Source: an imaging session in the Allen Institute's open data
# Sprint and rest: inhibition in the visual cortex of a mouse that gave up its task

For twenty minutes this mouse ran almost without pause, braked at most flashes of a grating, and caught 94% of the changes it was rewarded for noticing. By minute 38 it had earned its last reward. It spent the rest of the hour alternating five-second sprints with five-second rests, about a hundred times, while the same gratings kept flashing.

That habit made a natural experiment. The same inhibitory neurons in primary visual cortex met the same stimulus in two states, seconds apart. Running raised the activity of 94% of them, and about half began to rise before the wheel moved. At rest, most lost their sustained response to a repeated grating, and in some it reversed sign. A change of grating still got through in both states, long after the mouse had stopped acting on it.

## The circuit and the experiment

Cortical inhibition comes from several families of cells. Parvalbumin (PV) cells inhibit the cell bodies of excitatory neurons, and somatostatin (SST) cells inhibit their dendrites. VIP cells mainly inhibit other inhibitory cells, especially SST cells, which inhibit them in return. Layer 1, at the surface, holds further types that act on the tips of dendrites.

In this female mouse, just under four months old, all these families could express the calcium indicator jGCaMP8s. The recording does not tell them apart, so every assignment to a family below is a guess. It follows 449 cell bodies at eight depths from 40 to 308 µm, roughly layer 1 to the bottom of layer 2/3. "Upper" cells lie at 40–116 µm (152 cells) and "deep" cells at 244–308 µm (182 cells). Activity is given as ΔF/F, the fractional change in fluorescence, so 0.2 means 20% above baseline. Each cell was sampled about eleven times a second, which limits timing to about 0.1 s.

The mouse was head-fixed on a running wheel, at an early stage of training that comes before natural images. A horizontal or vertical grating appeared for 0.25 s every 0.75 s, with grey in between. Licking just after the orientation changed earned water, and licking too soon postponed the change. Cells are counted as responding only if they pass a statistical test that allows for the number of cells examined.

## 1. The flashes first pace the mouse's running, then lose their hold

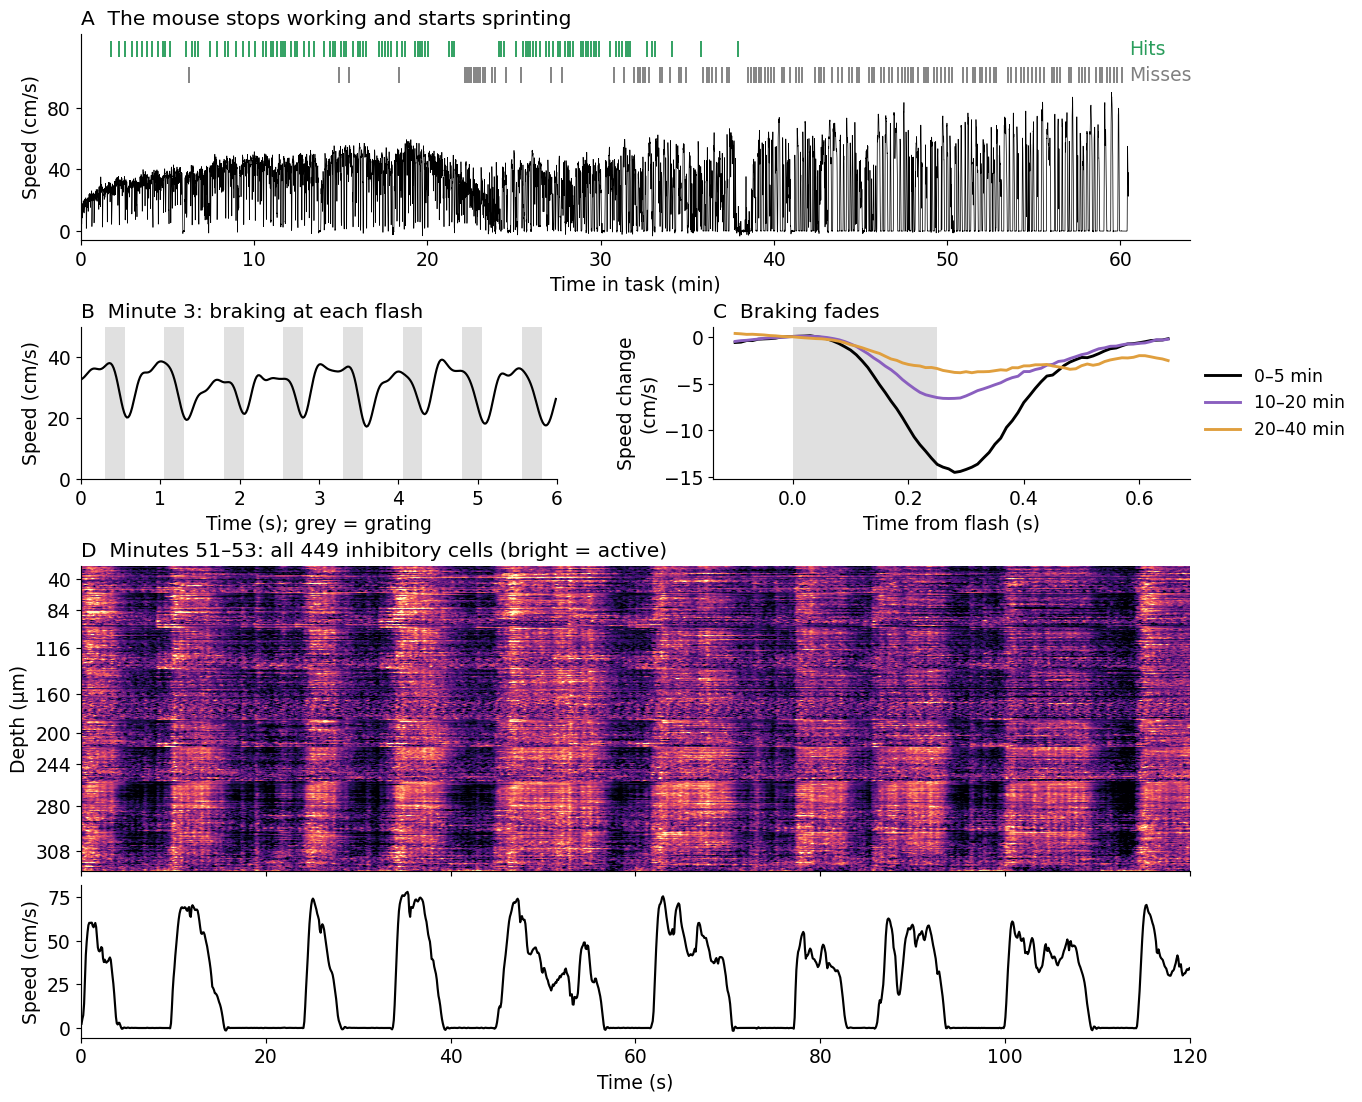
In the first 20 minutes the mouse ran 94% of the time and licked to 63 of 67 changes, typically after 0.41 s. It also licked to 14% of repeated gratings, so it was eager but discriminating.

Its running at first responded to almost every flash, even when it did not lick. In the first five minutes it slowed on 97% of lick-free repeats, by a median of 13 cm/s from about 32 cm/s. Braking began about 0.13 s after the grating appeared and was deepest near 0.27 s. The dip shrank to 6 cm/s in minutes 10–20 and to 4 cm/s in minutes 20–40.

Because this mouse slowed down to drink, the brake may be the first step of a response, launched at each flash and then cancelled. It could also be a reflex pause that habituates. The session does not separate the two.

After its last hit, with about 1.1 ml of water delivered, the mouse missed 88 changes in a row. Satiety is the likely reason, since it did not stop to drink any of eight free drops. The animal stayed vigorous: the last 21 minutes held 103 bouts of movement, with a median length of 5.6 s and a running speed of 50 cm/s, separated by rests of 5.2 s. The spout still registered about 1,300 touches, nearly all in fast sprints and unrelated to the flashes. Whether licks or bumps, they postponed changes, so three-quarters of late changes arrived during rests. The comparisons of running and rest below come almost entirely from the last 25 minutes, when the mouse had all but stopped working.

## 2. Running lifts nearly the whole inhibitory population

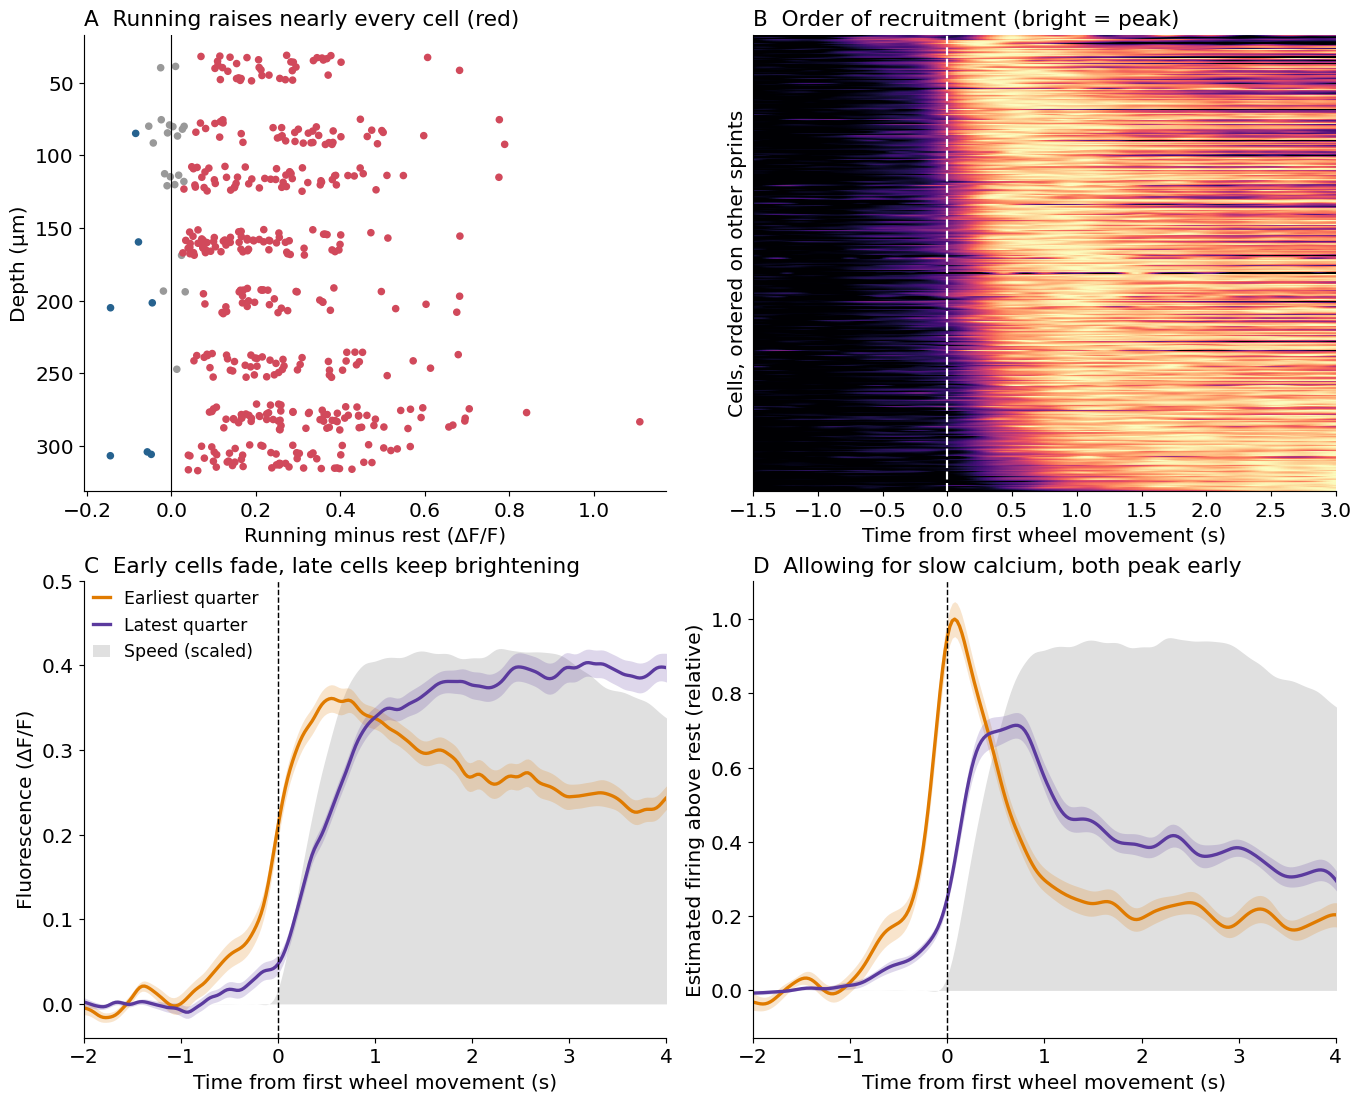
Of the 449 cells, 420 were more active during running than at rest, and only 7 were less active (panel A). The median increase was 0.23 ΔF/F, and the middle 80% of cells ranged from 0.06 to 0.46. Every depth took part, and mean activity followed speed with a correlation of 0.80. Much of the effect was a step: running at 15–30 cm/s already gave about two-thirds of the increase seen above 60 cm/s.

The same dependence shaped the working part of the session. About a second after a rewarded change, as the mouse slowed to drink, mean activity fell by 0.15. The cells that running raised most fell furthest (rank correlation 0.64). What looks like suppression by reward is probably, in large part, the loss of running.

The running effect belongs to the cells themselves. With the full glow of the surrounding tissue subtracted, 92% still rose and only 6% were suppressed. Brain movement brightens some cells and dims others, and each cell's sensitivity to it barely predicted its running effect (0.09).

Other work shows that running raises VIP, SST and PV activity together when visual stimuli are present (Pakan et al., 2016, eLife). On a plain grey screen, by contrast, 36% of superficial PV cells were negatively correlated with speed (Dipoppa et al., 2018, Neuron). The simple scheme in which running drives VIP cells to silence SST cells predicts a sizeable suppressed group, and none appears here. More probably, neuromodulators and stronger local excitation raise all the families at once. Very quiet cells could have escaped detection, however.

## 3. Cells begin to rise before the sprint, and join it in order

Across 83 starts from complete stillness, 256 cells (57%) were already more active 0.5 to 0.1 s before the wheel had moved a millimetre. Only 8 were less active. With all surrounding glow subtracted, 38% still rose early. The early rise averaged 0.046, about 15% of the eventual peak, and appeared on three starts in four. It involved 71% of deep cells and 53% of upper cells. Grating changes did not trigger these sprints: a start followed 29% of changes at rest and 34% of repeats.

The cells then joined in a repeatable order (panel B). Among the 374 with a large increase, the middle 80% reached half their peak between about 0.1 s before and 0.5 s after the first movement. The order in one half of the sprints predicted the order in the other half, with a rank correlation of 0.89. Deep cells typically reached half peak at 0.10 s and upper cells at about 0.22 s. The wheel reached half speed at about 0.3 s.

Part of this order may not be neural, since a cell's timing correlated with its sensitivity to brain movement (0.43). But the spread remained in the half of cells least sensitive to movement, and the rise before the start was unrelated to that sensitivity.

In long sprints at about 56 cm/s, the earliest quarter of cells faded from 0.35 to 0.24 between the first and fourth seconds. The latest quarter brightened from 0.29 to 0.40 (panel C). That slow climb may be accumulating calcium rather than rising firing, because late cells also dimmed more slowly after stops, over 1.1 s against 0.6 s. Firing estimated with allowance for slow calcium peaked near 0.1 s in early cells and 0.7 s in late cells, then declined in both (panel D). The make-up of inhibition seems to shift mainly within a sprint's first second.

Noradrenaline and acetylcholine axons in cortex both become active before walking begins. The noradrenaline signal then decays, while the acetylcholine signal persists (Reimer et al., 2016, Nature Communications). One guess is that the sharply peaking early cells and the more sustained late cells weight these two inputs differently. The early rise need not be a motor plan, since arousal or a shift of posture could also precede the wheel.

## 4. At rest, most cells lose their sustained response to a repeated grating

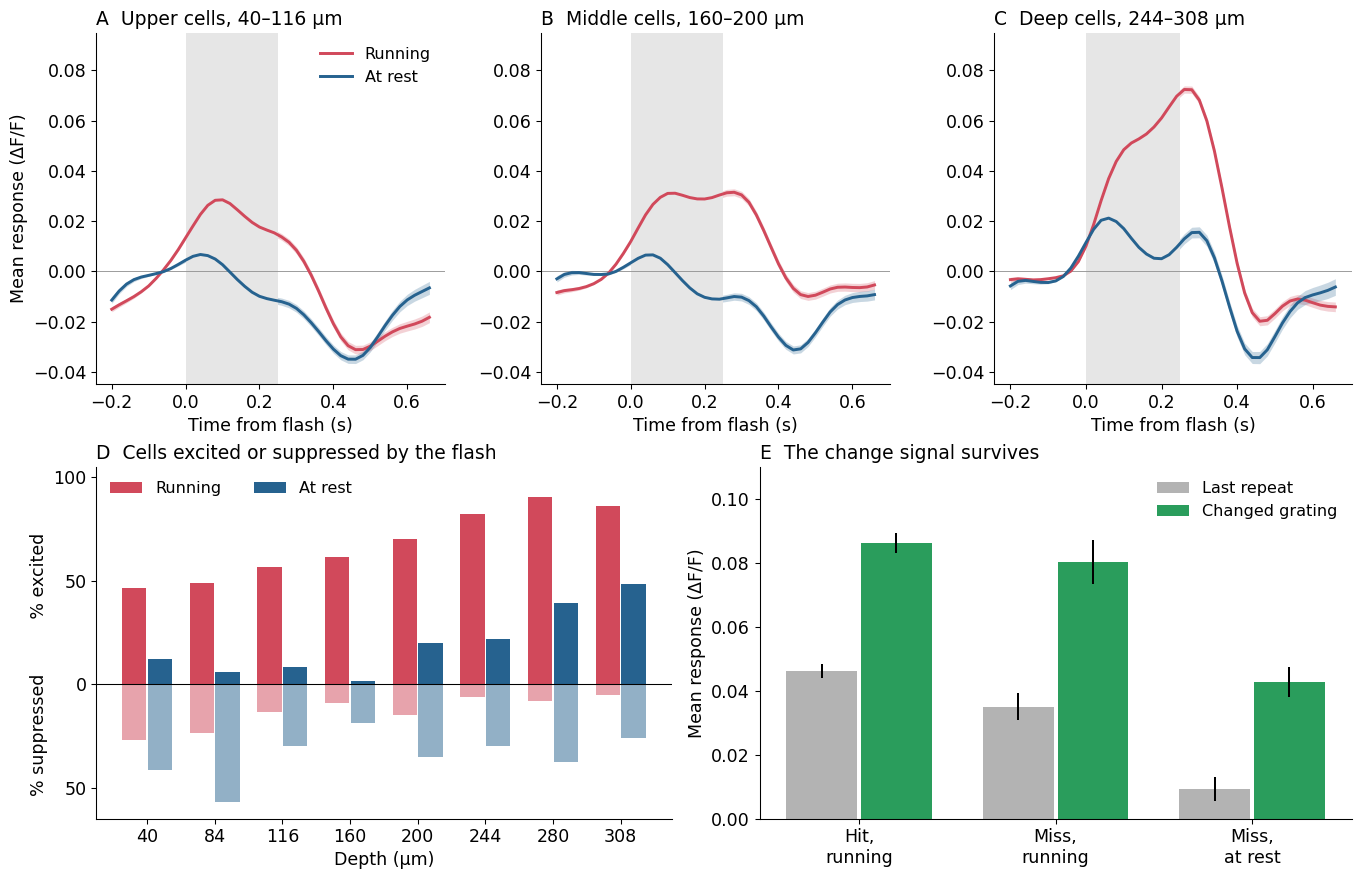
While the mouse ran, a repeated grating excited 310 cells (69%) and suppressed 56 (12%). At rest it excited 90 (20%) and suppressed 150 (33%). These responses compare activity 0.15–0.35 s after onset with the grey on either side, over 649 running and 505 resting flashes. With flash times scrambled, at most four cells passed.

Sixty-eight cells reversed from excited while running to suppressed at rest, and one did the opposite. The mean response of the population fell from 0.046 to 0.001, as rises and falls cancelled. The reversal belonged to this later part of the response. In the first 0.15 s at rest, 39% of cells were still above their grey level and only 2% below it; during running, 81% were above it.

Depth mattered in both states (panels A–D). During running, the excited share climbed from 46% at 40 µm to 91% at 280 µm. At rest, 42% of upper cells were suppressed and only 9% excited. Of the 87 cells excited in both states, 67 were deep. Even deep cells lost four-fifths of their mean response, from 0.074 to 0.015. They kept brief bumps at the grating's onset and offset and lost the sustained rise between them.

The effect saturated at moderate speed and ended quickly. The deep response was 0.058 at 15–25 cm/s, 0.076 at 35–55 cm/s and 0.075 at higher speeds, yet it was down to 0.020 within a second and a half of a stop. Rests with high background activity, a rough sign of arousal, did not restore it (0.021).

Orientation signals weakened at rest but survived. The cells' rises and falls on a single held-out flash distinguished horizontal from vertical 88% of the time during running and 71% at rest, against a chance level of 50%. Their overall levels, which took two or three flashes to follow a new orientation, did so 100% and 99% of the time.

The exact counts depend on how much surrounding glow is subtracted, but the contrast does not. With none subtracted, 425 cells were excited during running and 183 at rest. With all of it subtracted, the counts were 240 and 73.

Running is known to enlarge the responses of SST cells to large stimuli (Dipoppa et al., 2018), and high-contrast gratings tend to suppress VIP cells (Millman et al., 2020, eLife). A shift from VIP and layer 1 cells near the surface to SST and PV cells below would explain the depth gradient. The reversals suggest that each flash brings a cell both excitation and inhibition, and that running tips the balance by sustaining the excitation. Calcium indicators can also understate responses in weakly active cells, which may exaggerate the loss at rest.

## 5. The change signal outlasts the mouse's interest

A new orientation evoked more activity than the repeat just before it, measured over the first 0.3 s (panel E). The extra response was 0.040 ± 0.004 on 96 hits (mean and standard error). It was 0.045 ± 0.007 on 30 changes missed while running, and 0.034 ± 0.006 on 62 changes missed at rest. These did not differ detectably. Two successive repeats at rest differed by only 0.008.

The repeat response shrank at rest while the increment largely held. A change lifted the response from about 0.04 to 0.08 in the running mouse, and from 0.01 to 0.04 in the resting one. On held-out trials, population activity told a change from the preceding repeat 92% of the time on hits, 90% on running misses and 80% on resting misses. Sixty of those 62 resting misses came after the last hit.

The mouse therefore did not quit because its visual cortex had stopped registering changes. The failure probably lies downstream, in motivation or in the link to action. A modest effect of engagement remains possible: in the middle of the session, where hits and running misses intermingled, the increment was 0.048 on hits and 0.032 on misses, a difference short of significance.

The simplest mechanism is adaptation. Inputs tuned to the repeated orientation weaken, and the new orientation arrives through fresh ones. That would work whether or not the animal cares about the outcome.

## 6. The flashes seem to hold some cells down

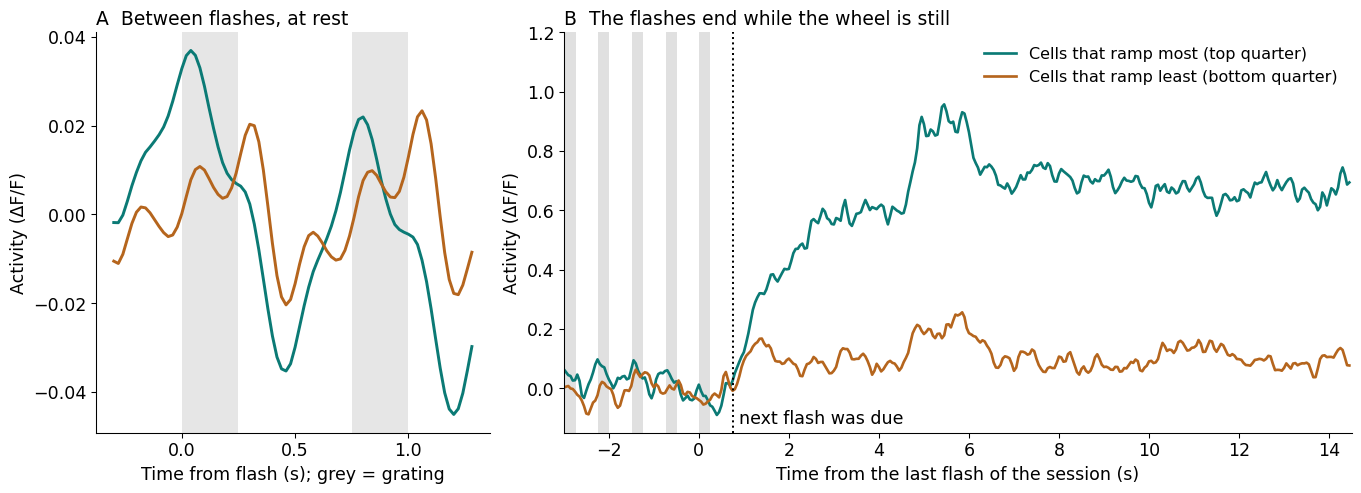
During running, 184 cells (41%) ramped upward in the last 0.3 s of grey before each flash. They made up 51% of upper cells and 35% of deep cells. Ramps were already present in 130 cells in the first ten minutes. The strongest ramping cells did the same at rest, peaking as the grating appeared and then falling (panel A).

Such a ramp could be a timed prediction of the next flash, or simply recovery from the last one. The end of the session offered one test. The flashes stopped while the mouse was at rest, and the wheel stayed still for another 14 s.

The ramping cells did not peak when the next flash was due. They kept climbing for seconds and stayed high (panel B). Over about the first four seconds, the quarter of cells with the strongest ramps gained 0.51, against 0.09 for the quarter with the weakest. That is about nine times their ordinary swing between flashes, and more than running gave them (0.39). Across cells, ramp size predicted the gain with a rank correlation of 0.44. In all, 168 cells (37%) rose more than in any comparable stretch of rest. By the same standard, ordinary stretches typically yielded one such cell, and never more than 51.

The start of the session showed a smaller mirror image. When the flashes began, the strongest ramping cells fell by 0.14 while the weakest rose by 0.14, although the mouse also slowed from 38 to 15 cm/s.

This favours recovery over precise timing. The small ramp looks like the start of a long climb that each flash cuts short. How far the flashes hold these cells down is uncertain, because the fall at the start was only about a quarter of the rise at the end.

VIP cells in well-trained mice ramp between familiar images and climb further when one is omitted (Garrett et al., 2020, eLife). The cells here behave similarly with plain gratings, early in training, and VIP cells released from SST inhibition are the natural guess. But the flashes started and stopped only once. The screen is assumed to have been grey before and after, and surprise could have enlarged the final climb. A second rise near five seconds has no known cause.

## 7. An apparent signal before the lick is probably brain movement

Early in the session, many cells seemed to announce a lick. On 152 repeats that drew a mistaken lick, compared with 980 that did not, 76 cells were brighter and 53 dimmer at 0.2–0.3 s. That is 0.1–0.2 s before the tongue typically reached the spout. The changes nearly cancelled, leaving a population mean of 0.007.

The pattern matched the way the same cells flickered together from frame to frame during lick-free running, a likely signature of tissue shifting through the focal plane. The correlation was 0.67 across all cells and 0.90 among upper cells, but only 0.22 among deep cells, few of which showed the signal. Allowing for the time course of braking removed the effect in most of the 129 cells.

The mouse brakes before it licks, and braking probably shifts the brain. A small true decision signal could lie underneath, but this session does not establish one. The rise before sprints is different: it has the same sign in nearly every affected cell, and it does not follow the flicker pattern.

## What this session suggests

In this one mouse, the activity of inhibitory cells and their sustained response to a repeated grating depended heavily on whether the animal was moving. Their extra response to a new grating depended little on movement, or on whether the mouse still answered it. Deep cells carried most of the visual excitation, while upper cells were more often suppressed and more often ramped between flashes.

Running and arousal cannot be separated here, because no pupil measurement was available. Slow drift in focus also prevents any claim about changes in activity level across the hour, although it cannot explain differences between sprints and rests seconds apart. Identifying the cells molecularly would test the main guesses: that the ramping cells are VIP cells, and that the deep cells whose sustained response needs running are SST or PV cells.

